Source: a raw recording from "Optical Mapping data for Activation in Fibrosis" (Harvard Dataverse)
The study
Voltage-dye mapping of paced atria from 7 animals, 3 control and 4 with a history of persistent atrial fibrillation, each paced from four sites, to record electrical activation. This is one recording of that set, not chosen for what it shows.
What is filmed: left atrial roof (epicardium) of an isolated, perfused goat heart, animal G19004, after at least 6 months of induced fibrillation; any arrhythmia was shocked away before pacing. Dye di-4-ANEPPS; blebbistatin suppresses contraction. The 'top' electrode (aortic side; may not match the screen side) gave an S1 train every 500-600 ms, then one premature S2. Left: raw fluorescence. Right: same field, -dF/F against the first 40 ms, fixed contrast -0.4% (black) to 3.8% (white), brighter = depolarised, lightly smoothed in space and time. Field 17 x 17 mm. 500 frames, 1.98 ms each (6 camera frames averaged), 3.301-4.291 s of an 8 s recording. Stimulus instants are not given; authors' analysis windows from movie start: last S1 beat 0-199 ms, S2 beat 299-369 ms (listed coupling 190 ms, unverified). Dim areas are noisy; drift and motion are uncorrected. The bright streak at left is not identified.

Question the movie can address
When, where and in what pattern does the signal change across the field around the paced beats and afterwards?

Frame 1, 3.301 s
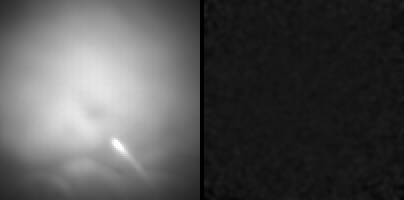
The atrial wall here is a sheet of myocytes joined by gap junctions. When a stimulus brings some of them to threshold, sodium channels open, current flows into resting neighbours and a depolarising wave spreads. Calcium current then sustains the action potential until potassium currents repolarise the cells and sodium channels recover, so the tissue can be excited again. Di-4-ANEPPS in the membranes reports this as a small fall in fluorescence, inverted in the -dF/F map, while blebbistatin blocks myosin so that the wall moves little. Months of fibrillation are known from other work to shorten atrial action potentials and refractoriness, and fibrosis can separate muscle bundles and make conduction slow or uneven. The last S1 beat tests conduction through rested tissue; the premature S2 tests it when recovery may be incomplete.

At this moment the epicardium is probably in diastole, polarised and excitable, since the previous S1 should have been 500-600 ms earlier. The map is uniformly near zero, with no wavefront anywhere in the field. That fits rest but cannot prove it, because this frame belongs to its own 40 ms baseline. The uneven raw fluorescence probably reflects illumination, dye loading and wall curvature rather than voltage.

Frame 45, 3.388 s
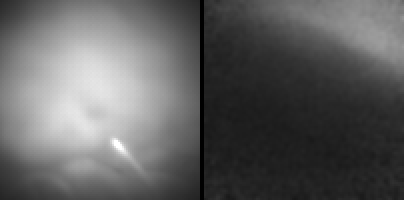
The last S1 beat has reached the field: myocytes along one edge and its corner are depolarising as sodium current passes through gap junctions into resting cells ahead. The atrium stayed flat through 3.359 s, including after the baseline window closed, which strengthens the earlier reading of diastole. The corner signal rose faintly at 3.374 s, and by 3.388 s an oblique band of depolarised tissue extended about 5 mm in from the corner.

The front is continuous, with no gap or island of unexcited tissue behind it, so at this resolution conduction looks unbroken despite the fibrillation history. Its gentle curve suggests a source outside the field, probably the "top" electrode, though orientation is unconfirmed. If the wave started at that corner, this advance implies a few tenths of a metre per second, a rough guess. The graded edge and the slight lift ahead probably mix electrotonic spread with smoothing, light scatter and signal from deeper layers.

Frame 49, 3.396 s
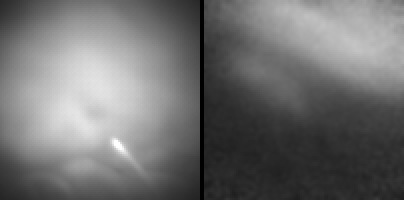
The S1 wave is now activating the atrium in two places. Myocytes behind the main front keep depolarising as it advances about 2-2.5 mm in 8 ms, roughly 0.3 m/s, which is on the slow side for atrium and could suit conduction across fibres if this is true surface conduction. Meanwhile a separate elongated patch, a few millimetres ahead and roughly parallel to the front, has begun to depolarise. It emerged faintly at 3.392 s and strengthened steadily to 3.396 s, so it is not flicker, while the strip between remains slightly less depolarised.

Current probably reached this patch by a hidden route, such as a deeper or endocardial bundle that outran the epicardium and is breaking through. Layers that activate out of step are known from other work in fibrillating goat atria [PMC7047215]. The weak signal could instead come from deep tissue that is already active beneath a resting surface, or a faint surface connection may be unresolved. The earlier reading of unbroken conduction therefore no longer holds for the whole field.

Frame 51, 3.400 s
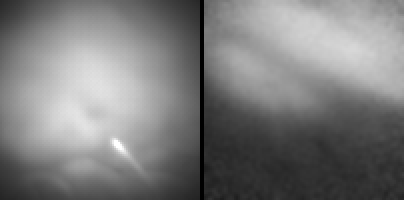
The second site is now acting as its own source of excitation. In 4 ms its myocytes depolarise much further, and the active region widens along its long axis toward the near edge of the field and by roughly 1.5-2 mm into resting tissue ahead. The main front keeps to its earlier pace, about 1 mm in the same time, so the second site is the faster of the two. The strip between them is also depolarising, presumably fed from both sides, but still lags, so activation there is late rather than blocked.

This growth strengthens the breakthrough reading: a brief signal from deep tissue alone would be less likely to spread and approach the main wave's strength, though lag or low signal within the strip remains possible. The patch has taken about 8 ms to rise, far longer than one myocyte's upstroke, probably because light from layers firing at different times is blended, with smoothing adding to it. Its elongation may follow fibre direction, where coupling is usually strongest. Tissue beyond both fronts remains at rest.

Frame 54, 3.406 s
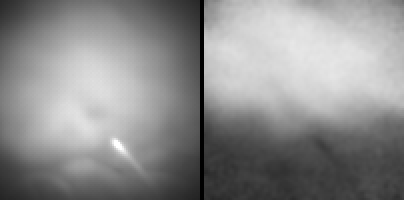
The two active regions have fused into one depolarised sheet. Between 3.400 and 3.404 s the lagging strip fills along most of its length, and by 3.406 s it nearly matches its neighbours, which confirms delay rather than lasting block there. The waves probably met in the strip and extinguished each other, since each had refractory tissue behind it, although blended layers hide any sharp collision line.

The breakthrough has reshaped the wave: the once oblique front now lies nearly straight across the field. It moves about 2-2.5 mm in 6 ms, near 0.4 m/s, both ahead of the second site and at the opposite edge, where the main front has sped up. The front is lobed, with a fainter tongue ahead and a dim oblique notch beside it, suggesting uneven coupling or bundle arrangement. Farther ahead, myocytes are mostly at rest; their slight lift may be scatter or early deep activity. The thin dark line there matches the unidentified bright streak, whose light probably carries little voltage signal, so it is not evidence of block.

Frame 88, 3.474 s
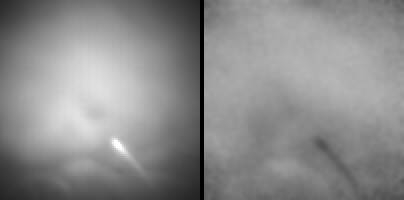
The S1 wave finishes crossing the atrium, then the whole sheet begins to repolarise. By 3.418 s both flanks of the front have run ahead, leaving a wedge of late myocytes between them; it continues the notch seen earlier, so slow coupling there looks real. The wedge mostly fills by 3.428 s, and one far corner depolarises last, between about 3.440 and 3.452 s, roughly 65-75 ms after the first faint rise. A distinct patch near the far edge stands out. It fires late, at about 3.42 s with the wedge, and coincides with a bright feature in raw fluorescence, so better optical signal explains its strength at least as well as another breakthrough.

Early-activated tissue has been fading since about 3.418-3.428 s and keeps about three quarters of its peak at 3.474 s. This gradual decline suggests potassium currents slowly overtaking calcium current, without a sharp repolarisation front. Most myocytes are therefore probably still depolarised and refractory. The late wedge stays dimmer, which may reflect weaker signal rather than earlier recovery.

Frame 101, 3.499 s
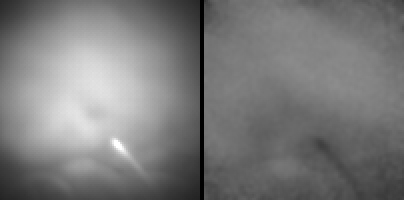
The whole atrial sheet keeps repolarising, with no new activation. Outward potassium current probably now exceeds the waning calcium current in most myocytes. Early-activated tissue loses about 30% of its remaining signal in 25 ms, in a smooth fall that leaves it near half its peak roughly 125 ms after the first rise. At that level most sodium channels are probably still inactivated, so the tissue should still be refractory.

The late-activated tissue fades alongside the early tissue, by a similar or slightly larger fraction, although it fired tens of milliseconds later. Repolarisation is therefore not simply retracing the activation wave. Late myocytes may have shorter action potentials, since coupling is known in other hearts to pull neighbours' recovery together; lower signal, drift or small motion could also produce the match. The far-edge patch fades with its surroundings and does not spread, which favours better optical signal there over a separate breakthrough.

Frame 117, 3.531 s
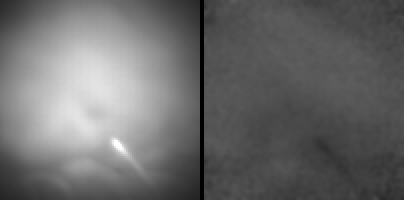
The S1 action potential is entering late repolarisation across the whole atrial sheet. Early-activated myocytes lose roughly 40% of their remaining signal in 32 ms, leaving perhaps 30% of peak about 155 ms after the first rise. At these voltages inward-rectifier potassium current probably joins the delayed rectifiers in pulling the membrane back toward rest. This current is often listed as increased by fibrillation, although in a dog model the increase was not significant at action-potential voltages [PMC11434634]. The fall is steady, with no abrupt final drop.

The dim wedge fades by a similar fraction and the far-edge patch nearly merges with its surroundings, so regional contrast shrinks without a moving recovery front. That supports weaker signal in the wedge, though drift could affect these low values.

No premature wave is visible yet. Sodium channels are probably starting to recover, but incompletely and perhaps unevenly. If the listed coupling is right, S2 will come within a few tens of milliseconds, when the tissue may be only partly excitable.

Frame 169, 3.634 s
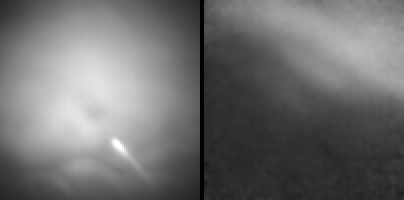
The S1 action potential finishes, and the premature S2 wave then captures the atrium. By 3.565-3.583 s the S1 signal has faded almost to a flat, low level across the sheet, so most myocytes are nearly repolarised. S2 rises faintly from about 3.590 s along the edge S1 entered from, unmistakably by 3.601 s. It appears almost at once along that edge, where S1 led at one corner. Its front is continuous, so enough sodium channels have recovered to sustain conduction.

S2 nevertheless travels more slowly. The main front moves at only 0.1-0.15 m/s, against 0.3-0.4 m/s for S1 in the same tissue, probably because incomplete sodium-channel recovery weakens each upstroke. At the flank beyond the S1 breakthrough the front stops within about 3 mm of the edge by 3.616 s and stays there, so conduction fails locally or nearly so.

From 3.628 s an elongated, slightly dimmer lobe lies ahead of the main front, behind a faint lagging strip. It sits about 5 mm along the front from the S1 breakthrough; only a fainter tongue beside it overlaps the end of that site. A deeper bundle could feed both, but the entry point into the epicardium is not the same.

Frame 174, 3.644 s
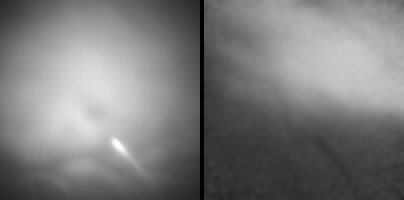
S2 fuses its two active regions: the lagging strip beside the lobe fills by about 3.638-3.640 s, joining them into one depolarised sheet. As in S1, the strip was delayed, not blocked.

The sharp side of the front then advances roughly 2-2.5 mm in 10 ms, about 0.25 m/s. That is about twice S2's earlier speed but only half of S1's in the same tissue. Sodium channels ahead may have had slightly longer to recover, and the merged, broader front probably supplies more current.

At the opposite flank, where S2 stopped about 3 mm from the entry edge, the myocytes beyond the stopped front only now begin to fire, some 40 ms after their neighbours at the edge. They depolarise in order from the middle of the field outward, so excitation reaches them sideways, around the failed stretch, rather than across it. Their signal rises dimly in faint oblique bands without a crisp edge, so bundles or layers probably fire out of step, although scattered light from deep activity could look similar. A weak tongue ahead of the lobe brightens and is absorbed. Tissue farther ahead remains largely at rest.

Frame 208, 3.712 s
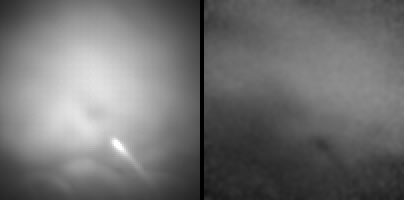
The S2 wave probably fails to cross the atrium: its front runs on about 1-1.5 mm by 3.656 s, creeps a little farther until about 3.667 s, then stops while tissue behind it repolarises. The flank that had been bypassed fills from the middle outward by about 3.655 s. Beyond a nearly stationary edge, a large region that includes the wedge S1 excited late rises by only about 15-25% of its S1 signal as the front arrives, then fades. Light scattered from active neighbours, or activity confined to some deep cells, could give so small a rise. A fixed border lasting over 40 ms suggests conduction block rather than delay, although the far strip is dim and noisy.

The premature beat reached this border roughly 235-240 ms after S1, longer than the 205-225 ms at the entry edge. Prematurity alone is therefore a weak explanation; longer refractoriness or weaker coupling there probably leaves too little current to excite the cells ahead. Beside the border, small patches near the bright streak activate ahead of the front and join it by 3.666 s, so conduction failed unevenly.

Activated myocytes have lost roughly 40% of their signal since 3.656 s. No wave has yet entered the blocked region from elsewhere, so re-entry is not seen.

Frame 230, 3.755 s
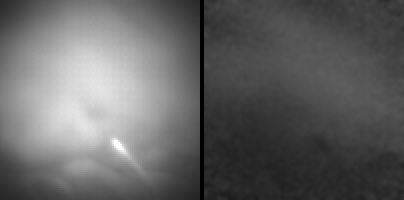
The S2 action potential is repolarising in place and no new wave starts. Activated myocytes lose roughly 40% of their remaining signal in 43 ms, in a smooth fall that leaves perhaps a third of peak about 155 ms after S2's first clear rise. Timed from their own upstrokes, myocytes in the middle of the field reach half recovery in roughly 75-90 ms, against 100-115 ms after S1. The premature beat has therefore shortened the action potential, as expected when calcium current has had little time to recover, though leftover S1 signal makes the exact figure uncertain.

The border with the unexcited region softens only because the active side fades; it does not advance. About 90 ms after the front stopped, the far tissue still has not fired and stays low, fading slightly, which strengthens block over delay. Those cells have probably regained excitability by now, but neighbours repolarising together no longer supply enough depolarising current to trigger them. No wave has come around the border either, so the chance of re-entry is probably shrinking, although a route outside the field cannot be excluded.

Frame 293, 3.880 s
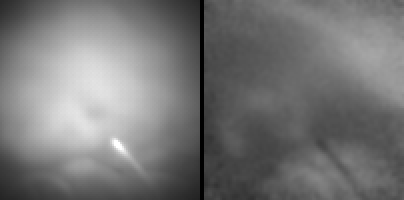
A new wave activates the atrium without an obvious stimulus. S2 fades until about 3.797 s; by 3.817 s myocytes depolarise at a corner that apparently led neither paced beat, then along the adjoining edge. This comes roughly 210 ms after S2's first rise and only about 440 ms after S1, too early for the next S1, though an unlisted stimulus remains possible.

The wave probably re-enters through deep layers or a path outside the field, made possible by S2's incomplete spread; a focal trigger could look the same. My earlier view that the chance of re-entry was shrinking now looks premature.

The sharp front advances about 2.5 mm from 3.839 to 3.860 s, near 0.12 m/s, then almost stalls. On the flank where the wave entered, it stops about 5 mm in from about 3.830 s, and the tissue just beyond, which S2 had excited well, rises by only about a fifth of its S1 signal. From about 3.860 s a small site in mid-field, in tissue S2 did excite, activates across dimmer tissue, and by 3.880 s so do tissue around the bright streak and patches in S2's blocked region. Cells in that region are therefore excitable, and excitation probably reached them by a hidden route. The diffuse lift elsewhere may reflect deep activity or weak, asynchronous depolarisation. No complete circuit is visible.

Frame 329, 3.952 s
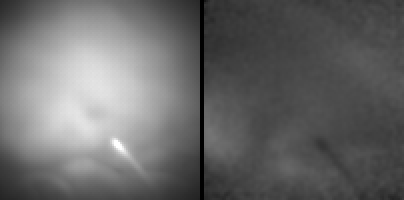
The unprompted wave finishes patchily and then fades. From 3.880 to 3.904 s myocytes depolarise in mid-field, which S2 had excited, and at a flank edge and near the far edge, which it had not. The sharp front barely moves, and a dim strip between it and the tissue around the bright streak fills only partly. Excitation therefore probably reached these patches by separate, possibly deep, routes.

The wave is strongest where S2 failed, at about 65-80% of the S1 signal, and weakest in a band just inside the entry edge that S2 had excited well. The two beats are thus partly complementary, which suggests that tissue fired by one was still too unrecovered to follow the next. In the weak band only some layers may have fired, or layers fired out of step, although scattered light could contribute.

The entry side is already fading by 3.880 s and the rest from about 3.904 s, leaving a third to two thirds of peak by 3.952 s. The flank-edge patch, among the last to activate, stays brightest, so recovery here loosely follows activation. Timed from local upstrokes, action potentials last about as long as after S2 or slightly less, and are shorter than after S1. No further wave has appeared yet, so sustained re-entry is not shown.

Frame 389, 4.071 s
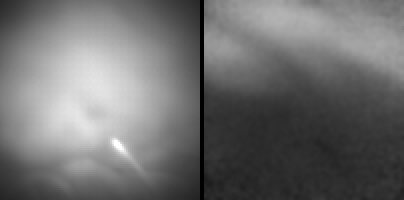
The atrium finishes recovering, then a fourth wave enters. By 4.011-4.031 s residual signal has faded almost everywhere, including the flank-edge patch, which suggests that patch was simply the last to repolarise. The sheet stays nearly flat for only a few tens of milliseconds before myocytes along what appears to be the paced beats' entry edge depolarise, faintly at 4.031 s and clearly by 4.051 s.

By 4.071 s the main front has advanced roughly 3-4 mm, about 0.15-0.2 m/s, and a separate patch is active beyond a lagging oblique strip. The arrangement recalls S1, but this patch lies at the flank edge of the field, about 4 mm from the S1 breakthrough and farther still from the S2 lobe. A shared deep bundle with several exits could explain all three, and so could a second wavefront entering from beyond the field.

The wave comes about 225 ms after the unprompted one, close to the 210 ms that followed S2. That spacing is compatible with recurrent re-entry or a repeating focus, but the paced-like entry also allows an unlisted stimulus. The rest of the field remains at rest.

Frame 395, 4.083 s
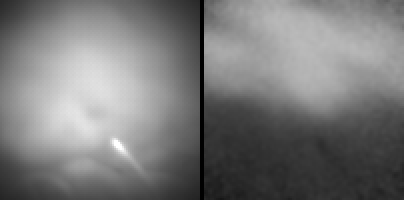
The fourth wave fuses as both paced beats did: myocytes in the lagging strip between the main front and the separate patch depolarise progressively, and by 4.079-4.081 s the two regions form nearly one sheet. Conduction across the strip was therefore delayed, not blocked. Delay just inside this edge recurs, which points to locally weak coupling or layered wall structure, but the place that fires early differs from beat to beat, so one fixed breakthrough does not explain it. What started the wave remains unknown.

Excitation then pushes forward as a rounded lobe in the middle of the field, advancing roughly 2 mm toward the bright streak in the last 6 ms, about 0.3 m/s and faster than this wave's earlier front. Current converging from both sides of the filled strip probably helps, although deep activity emerging at the surface could exaggerate the speed. The sharp flank ahead of the separate patch barely moves after about 4.077 s, suggesting that cells there are less recovered or more weakly coupled. The opposite flank fills a dim notch beside the lobe. Tissue farther ahead remains near baseline, so crossing is not yet assured.

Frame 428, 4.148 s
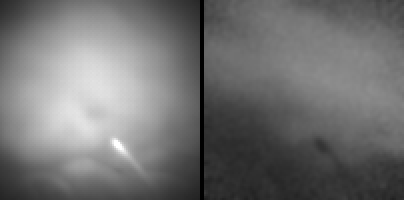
The fourth wave fills about two thirds of the field, then stops much as S2 did. The central lobe advances about 2 mm in 12 ms, near 0.15 m/s, and myocytes on both sides of the bright streak, including a small patch just beyond it, depolarise by 4.105 s. The lagging flank beside the lobe catches up within about 20 ms, so its notch was delay, not block. The opposite, sharp flank barely moves.

From about 4.114 s the border stays put for over 30 ms while excited tissue loses signal, and the far tissue remains near baseline. This resembles S2's failure and supports a persistent local weakness, such as poor coupling or long refractoriness. Recent activation by the unprompted wave may add incomplete recovery.

Excited myocytes lose roughly a third of their signal between 4.095 and 4.148 s, similar to S2 over a like interval. No wave has come round the border, so what started this beat remains unresolved.

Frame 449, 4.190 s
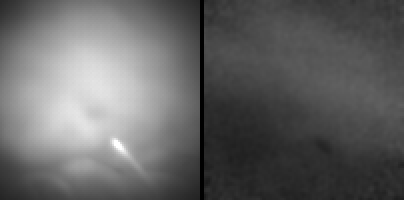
The fourth action potential is entering late repolarisation, and no new wave starts. Outward potassium current is probably returning excited myocytes toward rest: they lose roughly 40% of their remaining signal in 42 ms, smoothly, about 160 ms after the wave's first faint rise. S2 declined at a similar rate, so this beat shows no clear further shortening beyond S2's, although drift could hide a modest difference.

An oblique band nearer the stalled front stays highest and the entry corner is dimmer, but the corner's signal was smaller from the start. Both keep about 40% of their own peak, and the corner is still roughly twice as strong as the unexcited region. The contrast therefore reflects signal size more than early recovery; timed at half recovery, the corner leads by only about 20 ms, much as it led in activation.

The unexcited region still does not fire and the border only softens, about 75 ms after the front stalled, which strengthens block over slow conduction. No wave has returned through it. The unprompted wave appeared about 210 ms after S2, so a similar interval has not yet elapsed, and this quiet does not exclude another beat.

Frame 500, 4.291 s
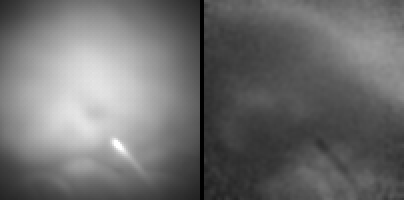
A fifth wave enters the atrium, with no stimulus known, so activity is recurring rather than ending. The fourth action potential fades through about 4.224 s; an oblique edge band depolarises from about 4.230 s, clearly by 4.241 s, about 200 ms after the fourth wave began. The front advances about 2 mm by 4.257 s, near 0.13 m/s, then slows. By 4.291 s tissue around the bright streak and a faint patch mid-field rise separately, across dimmer tissue.

The later spread closely resembles the unprompted wave, with the same mid-field and streak sites firing apart from the front, as the fourth resembled S2. The entry does not: this wave starts nearer the corner where S1 began, whereas the unprompted one started at the opposite corner. Beats 200-225 ms apart thus alternate between two patterns of spread, favouring re-entry or a repeating focus with alternating conduction over chance; a circuit is still not visible.

Parts of the far region fail on one beat and rise on the next, roughly every 400 ms. The band just inside the entry edge does the reverse, strong on S2 and the fourth wave and weak on the unprompted and fifth. Their block therefore looks rate-dependent, probably because cells recover too slowly to follow every beat, rather than the purely fixed weakness suggested earlier. The recording ends before this wave's outcome is known.

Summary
Atrial myocytes pass excitation through gap junctions: sodium current drives each front, and potassium currents later repolarise the cells so they can fire again. The sheet was quiet until the last S1 wave entered at one edge (3.374-3.388 s) and spread at about 0.3-0.4 m/s. A second site fired ahead of the front by 3.396 s, the two regions fused by 3.406 s, and the field was activated by about 3.452 s. The sheet then repolarised gradually until about 3.583 s. The premature S2 entered along the same edge by 3.601 s at only 0.1-0.15 m/s. On one flank it stopped near the edge and the tissue beyond was reached sideways about 40 ms later; elsewhere it stalled by about 3.667 s, leaving a far region with only a slight rise, probably because recovery or coupling there was inadequate. Its action potentials were shorter than S1's. Three further waves followed without a known stimulus. The first (from about 3.81 s) spread patchily and reached the far region; the second (4.031 s) repeated S2's fusion and stall; the third (4.230 s) spread like the first, though from another corner, and was unfinished at 4.291 s. Re-entry, a repeating focus and unlisted stimuli all remain possible.

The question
The movie answers this partly. Timing and surface pattern are clear for S1: edge entry (3.388 s), a second site ahead (3.396-3.400 s), fusion (3.406 s), then repolarisation with no sharp recovery front (3.474-3.531 s). S2 repeats the entry and fusion (3.616-3.644 s), with a local detour at one flank, but its front then stands still (3.667-3.712 s). Afterwards the signal rises three more times, 200-225 ms apart, in patchy (3.880, 4.291 s) and S2-like (4.071-4.148 s) patterns. The movie does not show what starts these waves, what deep layers do, or whether a circuit exists. Low signal, uncorrected drift and unknown stimulus times weaken readings in dim areas.

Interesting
A strip lags while tissue beyond it fires, in S1 (3.400 s), S2 (3.634 s) and the fourth wave (4.071 s). The early tissue is not the same each time: the sites lie about 4-5 mm or more apart along the front. That suggests a layered wall with several exits rather than one fixed breakthrough. I am fairly sure of the pattern, less of the cause. Simultaneous endocardial and epicardial mapping, then histology for fibrosis and fibre direction, would test it.

The far region stays nearly unexcited on S2 and the fourth wave, but parts of it rise on the third and fifth, while a band near the entry edge does the reverse. This alternation suggests that each area recovers too slowly to answer every beat. My confidence is moderate, since direction of entry also varies. Measuring local refractory periods and pacing steadily near 210 ms from several sites would separate recovery from direction of approach.

Waves recur near 210 ms without a known stimulus. Waves also follow S2 in four other hearts of this set, two of them controls, at intervals from roughly 115 to 340 ms, so such waves are not peculiar to a fibrillation history and a shared pacing schedule is less likely. Re-entry through unseen tissue or a focus could explain them; my confidence in either is low. Stimulus logs, the rest of the recording, panoramic mapping and targeted ablation would discriminate.

